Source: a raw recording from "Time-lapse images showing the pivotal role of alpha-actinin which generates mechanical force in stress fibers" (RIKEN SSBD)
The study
The authors use shRNA to reduce all four isoforms of the actin crosslinker alpha-actinin in mouse C2C12 myoblasts, with a non-targeting shRNA as control. They record myosin IIA and actin in stress fibers by confocal time-lapse, GFP-actin by FRAP, and single-cell migration by phase contrast on fibronectin-coated glass or 2.3 kPa polyacrylamide gel.

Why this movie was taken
It is one of several recordings of knockdown (not knockout) cells on glass, collected for comparison with control cells and with the gel. Cells were seeded sparsely and grown overnight. Grey is phase contrast (Nikon BioStation IM, 37 C, 5% CO2); there is no fluorescence, so alpha-actinin and stress fibers are not labelled. 25 frames, 10 min apart, 0 to 240 min; 0.441 µm per pixel, field 353 x 265 µm. No stimulus or drug is recorded. Of 7 focal planes 2 µm apart, the sharpest overall is shown throughout. Contrast is fixed, bright halos can clip, and drift and background are uncorrected. Whole-field brightness changes are probably instrumental, and stationary blurred rings or shading probably out-of-focus material or optics (both inferred).

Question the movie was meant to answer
How do the shape and position of a sparsely plated alpha-actinin knockdown cell on glass behave over 4 hours?

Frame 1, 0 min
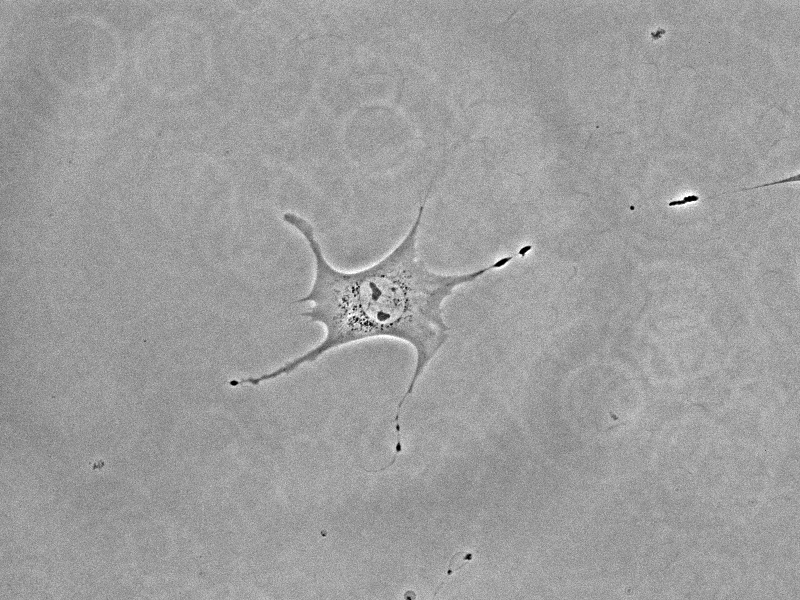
This is a single C2C12 myoblast on fibronectin-coated glass, with integrin adhesions gripping the substrate while actin and myosin II pull between them. Alpha-actinin normally crosslinks actin filaments in stress fibers, where its clusters alternate with myosin, and also at adhesions, so it helps carry contractile force to the glass. A migrating cell has to protrude on one side and release its adhesions on the other. The movie asks how a cell depleted of all four isoforms manages this balance; how much protein remains here cannot be seen.

The cell is well spread but multipolar, with several arms reaching about 145 µm across, end beads included, and no obvious single front. Its edges bow inward between the arms, as expected of a contractile cortex held at a few anchored points, so the cell probably still generates tension. Three arms taper into thin strands with dense beads, and fine fibers extend beyond some tips. These look like stretched tails or retraction fibers, suggesting that the cell body has pulled away from adhesions that have not let go. One arm ends in a blunter, broader tip that could be protruding. The nucleus, with prominent nucleoli and granules clustered around it, is that of an intact interphase cell. Direction of movement cannot be judged yet.

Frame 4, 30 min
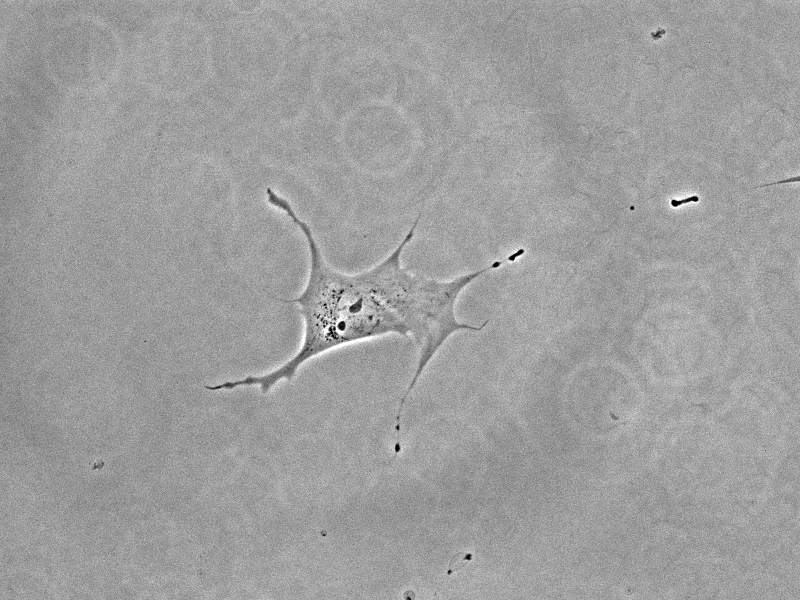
The cell is beginning to polarize: its contents shift toward two arms on one side while its anchors on the other side still hold. Both arms on that side advance about 12 to 14 µm, probably by actin polymerization at their tips. One of them looked like a stretched tail at first, but its bead disappears within 10 min, the arm thickens to a blunt end by 20 min, and a slender tip then grows past the old end, so it can still protrude.

The nucleus follows by roughly 13 µm, with the granules clustered ahead of it, probably drawn by actomyosin tension between the new and old attachments. Its nucleoli turn together by about 50° as it moves, so the nucleus is probably rotating as well as being displaced. Behind it the upper beaded tail gives only about 3 µm and the lower one holds, so the cytoplasm is stretched into a longer, thinner sheet; this suggests that rear release lags behind protrusion. A thin process also grows from this rear side, so polarity is incomplete. One cell without a control cannot tie this to alpha-actinin loss.

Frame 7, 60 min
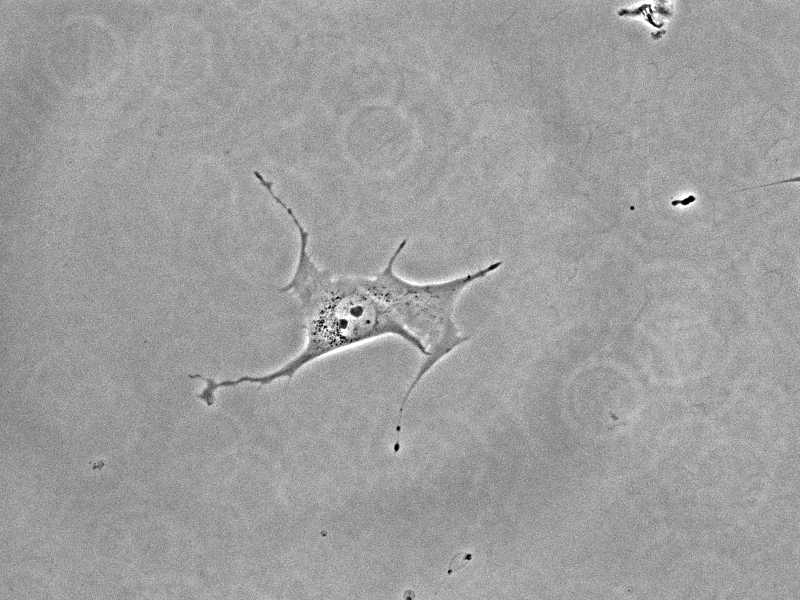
The cell is now partly releasing its rear: three processes there shorten by about 11 to 13 µm. In the long beaded tail, the beads merge into a dense rod that draws steadily inward. This suggests its distal adhesions have weakened and membrane and cytoplasm are being reeled back, probably by actomyosin contraction plus membrane tension. The thin rear process briefly flares before shrinking, so that protrusion did not stabilize. The lower beaded tail stays fixed while the others give way, so release differs from anchor to anchor.

The two front arms each gain roughly 9 µm, in bursts. One forms a small fan-like tip; the other becomes beaded, swells partway along, then lengthens in the last 10 min. The swelling could be an actin-rich wave moving outward, but this sampling cannot track it.

The nucleus barely moves, so neither release nor extension yet carries the body forward. A dense ridge develops between the nucleus and the fixed tail; it could be a fold, a ruffle or a contractile bundle.

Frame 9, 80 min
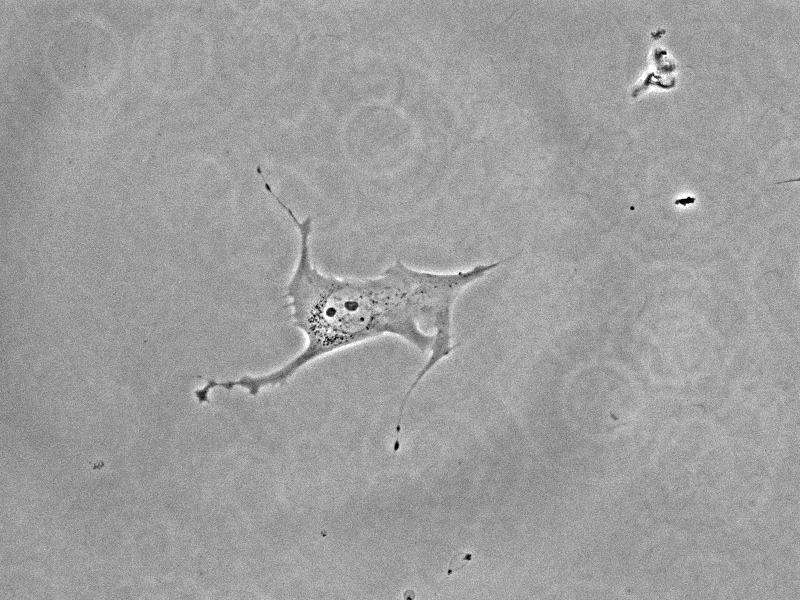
The cell now widens its front instead of lengthening it. A thin sheet fills part of the concave edge between the two front arms, advancing about 5 to 7 µm. It is a faint veil at 70 min and has short ribs by 80 min. Branched actin at the margin could produce the veil; the ribs could be microspikes or folds left by a slight pull-back.

The front tips stay nearly in place. The lower arm thickens and turns knobby, probably as cytoplasm flows in. The upper arm widens near its base, while its outer part thins to a beaded strand. The nucleus shifts 4 to 5 µm toward this side and turns about 20° further, as judged from its nucleoli.

At the rear, the short process withdraws about 10 µm, mostly in the first 10 min. The upper tail stops shortening as its dense rod disperses, and a fine fiber now shows beyond its tip, reaching about 5 µm at 70 min and 11 µm at 80 min. It lies along the line the tail once occupied, so it could be an old retraction fiber refilling or a new filopodium. The lower tail holds. The dense ridge broadens into a curled lobe beside a bright crescent, favoring a fold or ruffle over a taut bundle, although a gap opening in the stretched sheet is also possible.

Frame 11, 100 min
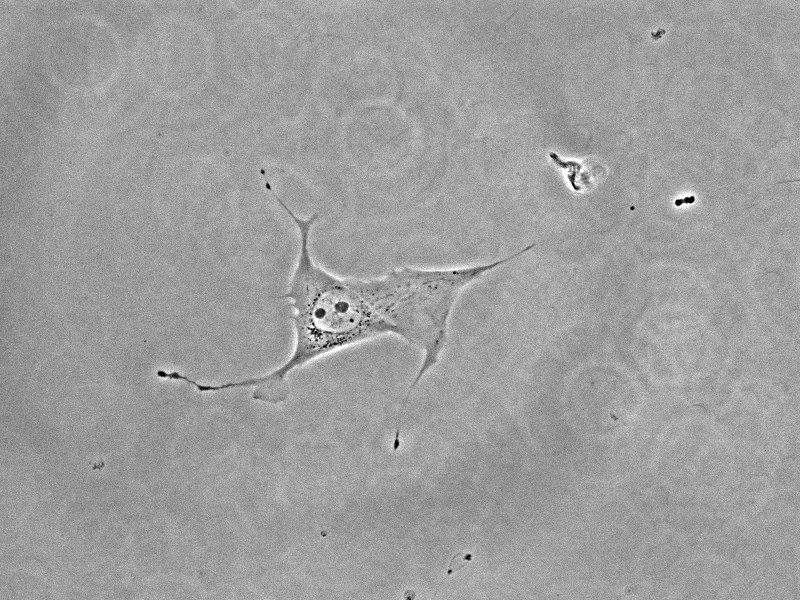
The cell is now pulling itself in two directions: its lower front arm advances about 19 µm, but the upper rear tail also regrows by about 18 µm. The front arm first smooths its knobs into a blunt tip by 90 min. It then extends further as its shaft thins and beads, and a thin lateral veil opens nearer the body, probably a new branched-actin lamella. The rear tail stays put until 90 min, then lengthens along the line of the fine fiber and of its earlier withdrawal, ending within about 2 µm of where its tip stood at the start; it may be reusing old attachments. Rear release there was therefore reversible, and polarity is not settled.

The nucleus moves only about 5 µm frontward, and the sheet between the front arms does not advance. At the lower tail, the strand thins almost to invisibility. The end bead creeps about 1 µm cellward and the smaller bead merges with it into a short spike, so the fiber is probably still intact and pulling. The curled lobe and bright crescent become continuous sheet by 90 min, so a fold flattened or a small gap closed.

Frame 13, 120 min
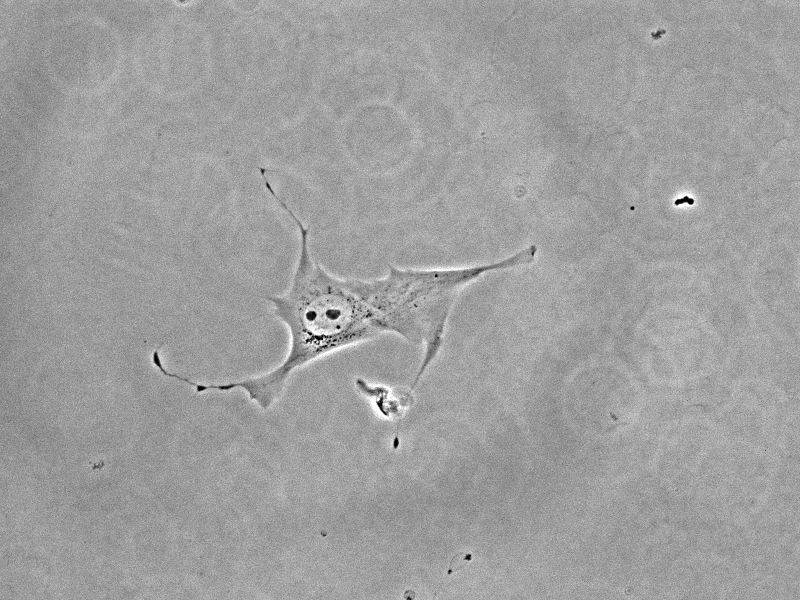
The cell is building new protrusions at both ends, so its contest for polarity stays unresolved although the body continues to creep frontward. Between the front arms, small bumps on the edge give way to a rounded lobe by 110 min, then a pointed, flat sheet roughly 8 µm out by 120 min. The lobe could be a ruffle or bleb later replaced by actin-driven spreading. Along the lower front arm, the veil near the body is gone at 110 min while one lies far out near the tip; by 120 min that too has collapsed and a larger triangular lamella stands near the body. The arm's dense end meanwhile curls about 10 µm sideways, toward the upper front arm, without reaching farther from the body. Protrusion is readily triggered there, but poorly stabilized.

The upper front arm loses its forked branch and thins, with its tip held. The nucleus advances about 5 µm.

At the rear, the regrown upper tail broadens into a blunt, probably adherent tip without lengthening; drifting debris passes it, so a contact effect cannot be excluded. The lower tail's fiber is visible toward its slowly creeping bead at 110 min, so this tether is still in place.

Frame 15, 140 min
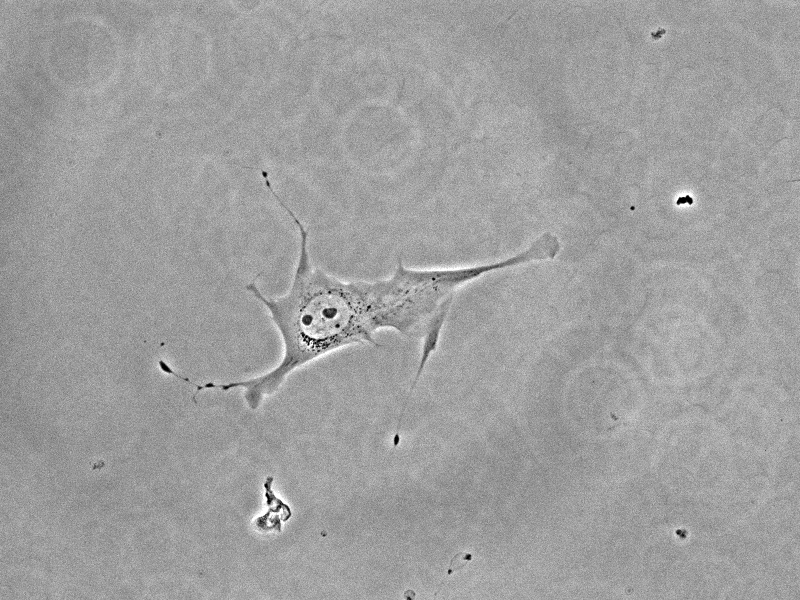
The cell now puts its most sustained growth into the end I have called the rear, so its frontward bias is weakening. The upper rear tail lengthens by about 11 µm over both intervals and flattens into a small fan, as expected if branched actin is pushing a thin lamella that has gripped the glass. Growth continues after the debris has moved well away, making ongoing debris contact an unlikely cause.

Both established front arms give ground: the lower tip draws back about 4 to 5 µm, mostly by 130 min, and briefly trails a curved fiber; the upper retracts only about 1.5 µm. Between them, the pointed sheet grows roughly 10 µm into a new arm with a flared tip. The lower arm's triangular lamella collapses to a spike, then a rounded lobe appears.

The nucleus stops advancing, probably because opposing pulls nearly balance. The lower tail's strand is now clearly continuous to its bead, which creeps about 1 µm cellward, so that strand is probably under tension. A spindle-shaped swelling near its base probably holds displaced cytoplasm.

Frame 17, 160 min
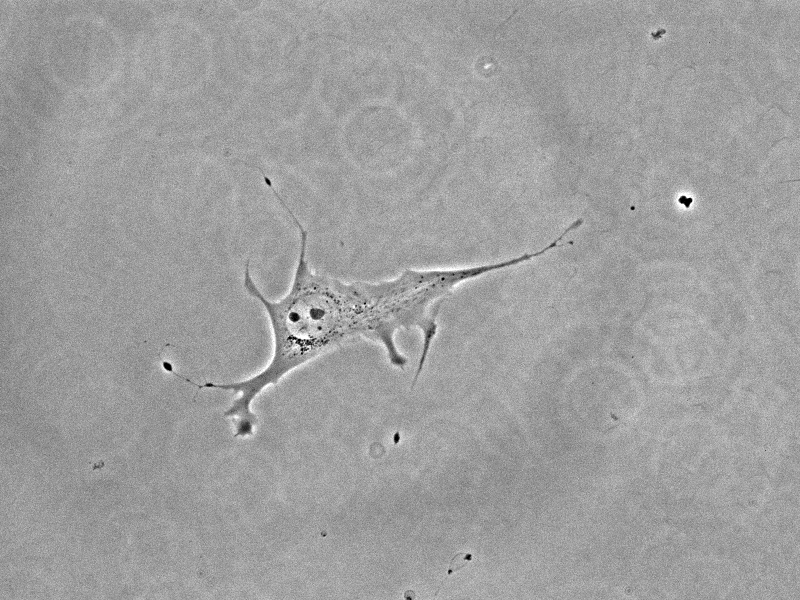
The cell renews its frontward creep while still extending rearward, so it stretches between opposing protrusions. The nucleus resumes moving, about 3 µm per 10 min toward the front arms, where the arm between them lengthens steadily by about 11 µm. On the lower front arm, the rounded lobe extends about 12 µm and ends in a dense, spiky knob with a smaller point beside it; the bright halo suggests a thick ruffle or poorly spread tip. That arm's older distal bead barely moves, but the upper arm's two end beads fuse by 150 min and its tip is drawn in about 3.5 µm, so its anchor is slipping.

At the rear, the upper tail's fan narrows, then gains roughly 10 µm in the last 10 min as a thin, forked strand: extension continues, but the lamella is lost. Nearby, a spike beside the lower tail becomes a 14 µm process with a broadened, probably adhesive foot.

The lower tail's fiber fades until no link to its bead is visible. The bead still creeps about 1 µm cellward, so an unresolved tether is more likely than a fragment left on the glass.

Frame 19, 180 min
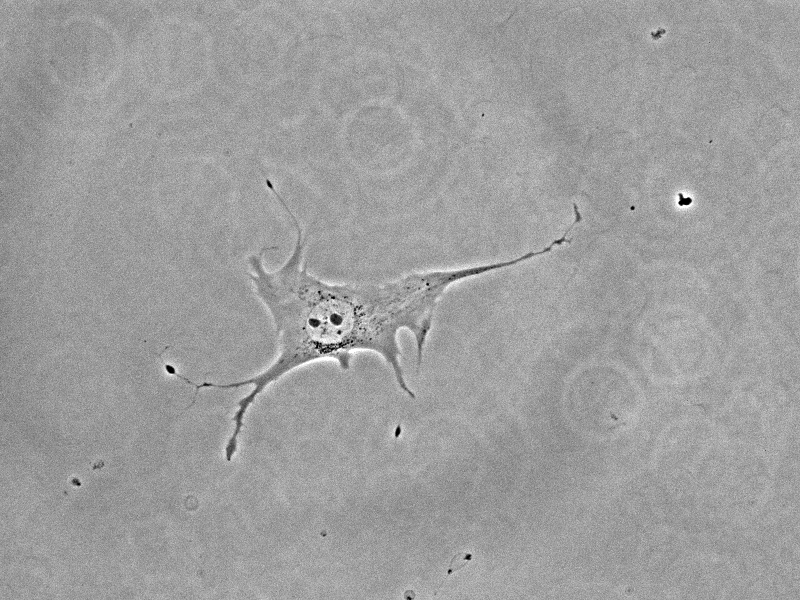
The cell has reversed its body movement: the nucleus shifts about 9 µm rearward, nearly all in the last 10 min, undoing roughly the last hour of its frontward creep. The balance of pulls has probably tipped toward the rear adhesions, although cytoplasmic reflow could contribute.

The front has not collapsed. The middle arm curls into a hook by 170 min, then shortens and broadens into a thin, short-spiked lamella that fills the gap toward the upper arm, leaving a curved fiber along the hook's old path. The lower arm's dense knob becomes a slender, jagged process reaching about 12 µm farther, so it did not need a stable fan to keep extending.

At the rear, the upper tail turns sideways at its tip rather than lengthening. The newer process loses its broad foot but gains about 15 µm, and a stub buds beneath the nucleus. Beside the newer process, the lower tail's own shaft draws back about 8 µm. Its bead, which had crept about 4 µm in all, moves another 3 µm cellward in step with this withdrawal. It is therefore probably still tethered to the tail by an unresolved fiber.

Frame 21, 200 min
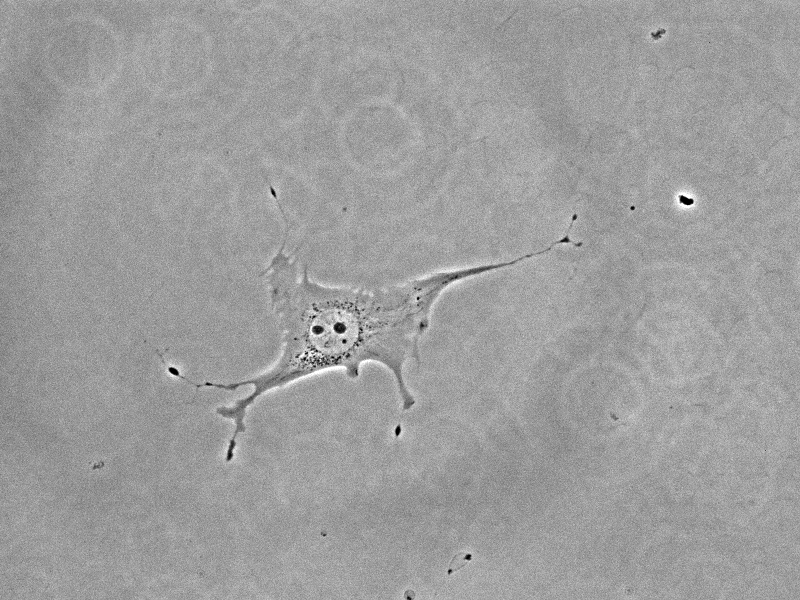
The cell is losing spread area at its front and drawing those processes into beaded strands, without yet committing to the rear. The lamella beside the upper front arm fills its gap by 190 min, then pulls back into a ragged sheet with fine ribs, probably retraction fibers. The upper arm thins to a faint strand and its bead comes in about 3.5 µm, so that anchor is slipping or its tether is shortening.

The lower arm's newest process keeps its tip position, but its outer shaft narrows to a thread ending in a dense rod, while a flat side lobe extends nearer the body. Beaded tails can therefore form from recent protrusions as cytoplasm drains out past a held tip.

At the rear, the upper tail's end thins into a forked, beaded strand. The lower process regains a broad foot, apparently joined at 190 min by a faint fiber to the old bead. The original tail shaft is shrinking away beside it, so this process has either touched the bead anew or taken over the old tether. The bead itself barely moves. Sheet fills the notch between the two. The nucleus shifts about 4 µm, mostly sideways toward the concave edge, so the rearward reversal has not continued strongly.

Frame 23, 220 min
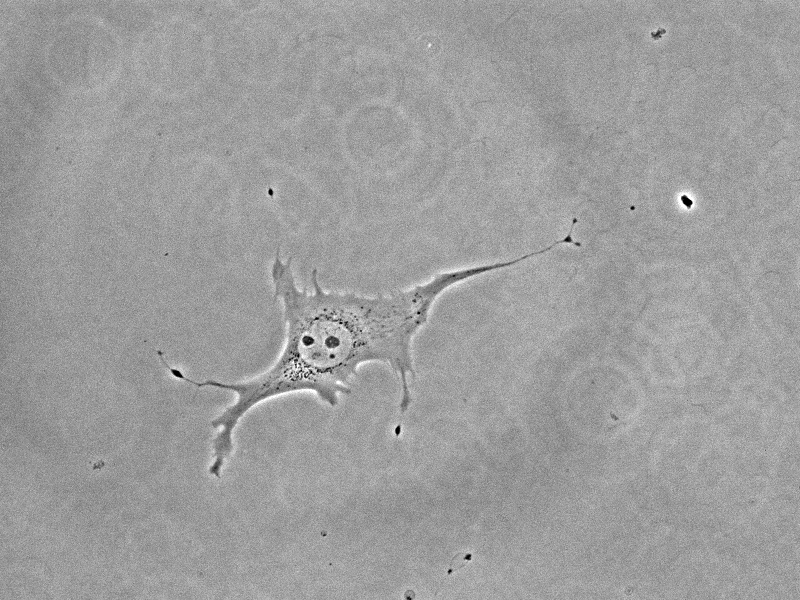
The cell shifts its body back toward the front, now mainly along the lower front arm. That arm's side lobe spreads into a broad lamella by 210 min while the thread leading to the dense rod thickens. By 220 min the lamella narrows and the arm lengthens about 9 µm with a blunt, irregular tip. A drained strand is thus reversible: cytoplasm probably refilled it past a tip that had stayed attached. The nucleus follows by about 6 µm, faster in the second interval.

The upper front arm's ragged sheet shrinks to a spiky stump. Its strand is still faintly visible at 210 min, when the bead is elongated and pulled about 1 µm farther in. By 220 min the strand is no longer visible, and the bead rounds up and springs back about 1 µm, as expected if the strand broke or lost tension. Beneath the nucleus, the stub gives way to a ribbed edge, then a pronged lobe.

The rear sheet draws in slightly and the lower process loses its foot again, but the upper tail's forked tip holds, so the rear follows without clearly releasing.

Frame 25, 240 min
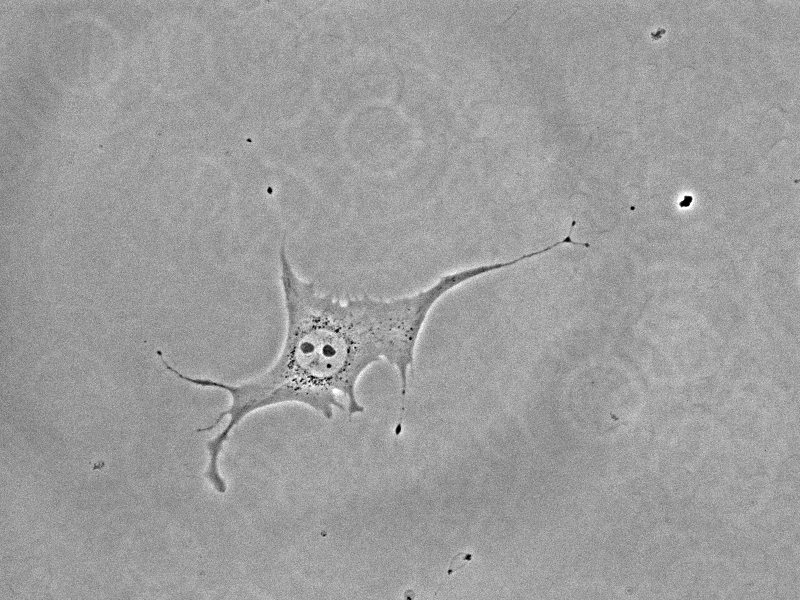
The cell ends the recording still multipolar, with its body creeping toward its lower margin while it remodels nearly every anchor. The nucleus shifts about 4 µm toward the edge between the lower front arm and a new process beneath it. That arm's blunt tip condenses into a dense knob by 230 min, then spreads into a flat foot about 7 µm farther out, so a knob need not mean retraction. In the neighbouring strand the rod disperses cellward while the tip holds, probably as cytoplasm redistributes along it.

The upper front stump becomes a single taper, its fine end reaching about 8 µm toward the old bead, perhaps along a residual fiber. The bead itself drifts about 1 µm farther from the cell, so little cellward pull reaches it. Beneath the nucleus, a thin beaded process appears by 230 min and gains a broad, probably adhesive foot by 240 min.

At the rear, the lower process drains into a beaded strand now visibly leading to the old bead, so the cell is still, or once again, tethered there. The upper fork holds. Over 4 h, protrusion continued but rear release stayed incomplete; without a control cell, this cannot be attributed to alpha-actinin loss.

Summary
A crawling myoblast moves when protrusion, adhesion, actomyosin pulling and rear release are coordinated. This cell kept protruding but released its old anchors slowly and incompletely. It started as a multipolar cell spanning about 145 µm including end beads. By 80 min it had shifted its body toward two front arms, turned its nucleus by about 80°, and partly withdrawn one rear tail. That tail regrew by 100 min to about its starting point, fanned out at 140 min, and then drained into a forked strand whose tip held, so the cell's span reached about 195 µm by 160 min and was the same at 240 min. New arms formed between the front arms and beneath the nucleus, and most changed form within tens of minutes. The nucleus advanced, paused at 140 min, and reversed by about 9 µm between 160 and 180 min. It then turned toward the lower front arm, probably as the balance of traction shifted. The lower tail's bead was never quite fixed: it crept about 3 µm cellward by 140 min and about 8 µm by 240 min, fastest while the tail's shaft withdrew.

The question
The movie answers this clearly for one cell. The cell stays attached, multipolar and concave-edged throughout, and replaces arms rather than settling on one front (0, 80, 140, 180 and 240 min). Its nucleus ends about 35 µm from its start, roughly 9 µm per hour net; summed steps of about 70 µm reflect pauses and a reversal. The rear tail still reaches outward at 240 min, so the body moves while the cell lengthens. For knockdown cells generally, the answer is only partial. Actin crosslinkers such as alpha-actinin help carry myosin force along stress fibers to adhesions (PMC11347286), but traction, adhesion and protein levels were not measured here. Two control cells filmed in the same way also held long rear tails and drew out beaded strands, and their nuclei moved about 33 and 49 µm net. Another knockdown cell moved only about 7 µm, and two more divided. Neither slow release, elongation nor speed can therefore be assigned to alpha-actinin loss from these few cells.

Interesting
1. The nucleus rotates as the cell polarizes. Its three clearest nucleoli turn together by about 50° in 30 min and 80° by 80 min, keeping their spacing to within about 1 µm, which favors rotation of the whole nucleus over nucleolar remodelling; tilt could still contribute. The line joining the two largest then drifts within about 35°. A control nucleus also changes orientation, so this need not be a knockdown effect. Three-dimensional imaging with chromatin and nucleolar labels, with and without LINC-complex disruption, would test what drives it.

2. Arms drain into beaded strands while their tips hold, and some refill. Membrane tension with weakened cortical support could cause pearling, making thin tails reserves for re-extension; models of membrane tubes show that local differences in membrane composition can also make beads (PMC7018976). I am confident of the shape change, less of the mechanism. Membrane, F-actin and paxillin imaging, plus tension measurements, could test it in control and knockdown cells.

3. The two old beads behave differently when their links fade. The lower tail's bead keeps moving cellward while its fiber is invisible, so an unseen tether probably still transmits force. The upper front arm's tip bead moves in about 10 µm between 140 and 210 min while its strand can be seen, then goes back out about 2 µm once the strand is no longer visible, as expected if the strand broke or slackened and something beyond the bead pulled it back. Membrane labelling and laser cutting of a strand would show whether a bead recoils in this way.

